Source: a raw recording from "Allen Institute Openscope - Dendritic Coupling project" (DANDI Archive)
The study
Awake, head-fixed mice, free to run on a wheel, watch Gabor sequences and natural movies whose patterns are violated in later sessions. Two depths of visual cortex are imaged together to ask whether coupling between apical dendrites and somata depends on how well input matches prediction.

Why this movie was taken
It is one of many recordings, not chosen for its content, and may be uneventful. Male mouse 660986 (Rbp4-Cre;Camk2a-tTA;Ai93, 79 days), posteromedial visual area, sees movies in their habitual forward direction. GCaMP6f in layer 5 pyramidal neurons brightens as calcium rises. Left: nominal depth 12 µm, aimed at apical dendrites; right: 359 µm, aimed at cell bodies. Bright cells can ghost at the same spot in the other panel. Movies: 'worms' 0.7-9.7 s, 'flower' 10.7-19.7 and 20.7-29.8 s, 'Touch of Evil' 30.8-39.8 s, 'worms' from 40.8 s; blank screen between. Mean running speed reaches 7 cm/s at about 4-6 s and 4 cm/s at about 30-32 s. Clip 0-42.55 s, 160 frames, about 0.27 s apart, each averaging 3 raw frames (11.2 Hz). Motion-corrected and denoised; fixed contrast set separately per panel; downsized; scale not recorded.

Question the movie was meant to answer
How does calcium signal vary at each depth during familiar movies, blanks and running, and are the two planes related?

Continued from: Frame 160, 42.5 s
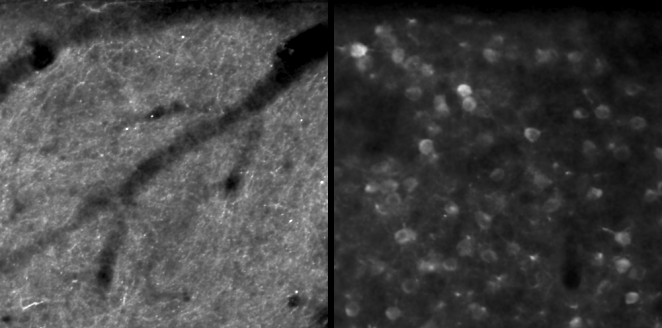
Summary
Layer 5 pyramidal neurons join two compartments: a soma, and an apical tuft in layer 1 that, in other work, receives much long-range feedback. Spikes can back-propagate into the tuft, and dendritic calcium spikes can drive bursts at the soma. GCaMP6f showed both depths resting at a low level, broken by brief events in changing sets of neurons. Single tufts and somata fired from 2.4 s, and wider waves followed at 5.1-9 s, including one arbor that fired at both 4.0 and 8.3 s. From 11 to 26 s, with the mouse still, mostly single somata fired, with few arbors. Tuft waves returned at 26.2-30.0 s as movement resumed. A joint wave at 31.6-32.1 s collapsed by 32.6 s, and somata restarted just before tufts (33.2-33.7 s). Further waves came at 33.7-35.1 s, when the arbor of 6.2 s fired again with the same soma, and at 41.5-42.3 s. By 42.5 s layer 1 was nearly silent, while a few somata stayed elevated.

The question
Partly answered. Calcium in layer 1 came as short events along connected branches, mostly gone within about half a second of their peak; somatic signals often lasted longer, sometimes for seconds. Active area in the two planes rose and fell together (r about 0.77), but not one-for-one: somata saturated without arbors at 13.4, 17.1 and 24.6 s. In V1, nearly all tuft events are seen at the soma, whereas about 40% of somatic events fail to reach the tuft [PMC6974354], which fits. The best pairs are those that repeated: the left-margin arbor with a lower-left soma (6.2, 34.5 s) and right-margin branches with a right-edge soma (5.1-5.4, 28.4, 34.0 s); no trunk was traced.

Tuft activity was about five times larger in the two periods of recorded running (about 4-8.5 and 25.5-34 s) than outside them, yet waves at 34.5-35.1 and 41.5 s came without running. Other work finds running often accompanies lower activity in this area during stimuli [PMC8967903], so one clip cannot establish cause. Waves followed the onsets of 'Touch of Evil' and the last 'worms' but not 'flower', one soma was active before it could plausibly respond to the last onset, and branches also fired in blanks (10.2, 40.1 s). Separate contrast prevents comparing amplitudes between depths.

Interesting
First, active sets replaced one another within about 0.3-0.5 s (28.1-28.9, 31.6-32.1 s). Local inhibition or shifting feedback could produce such handoffs. I am fairly sure of the turnover but not of its cause. Repeated showings could test whether the order recurs, and silencing layer 1 interneurons whether it needs inhibition.

Second, some compact deep profiles repeatedly tracked particular branches: one near the right edge lit with the same set at 9.1, 27.0 and 40.1 s, and did so again in another session of this mouse, whereas large somata that happened to fire with it differed. They may be trunks of deeper neurons, whose somata would explain some unmatched tufts. My confidence is fairly high for the pairing, moderate for the trunk identity; a structural stack tracing them up and down would decide.

Third, somatic signals fell at very different rates, with half-times from about 0.5 s to 1.6 s. Continued firing in some cells is my favoured reading, with moderate confidence; calcium load, clearance and display saturation could contribute. Simultaneous cell-attached recording would separate spiking from clearance.

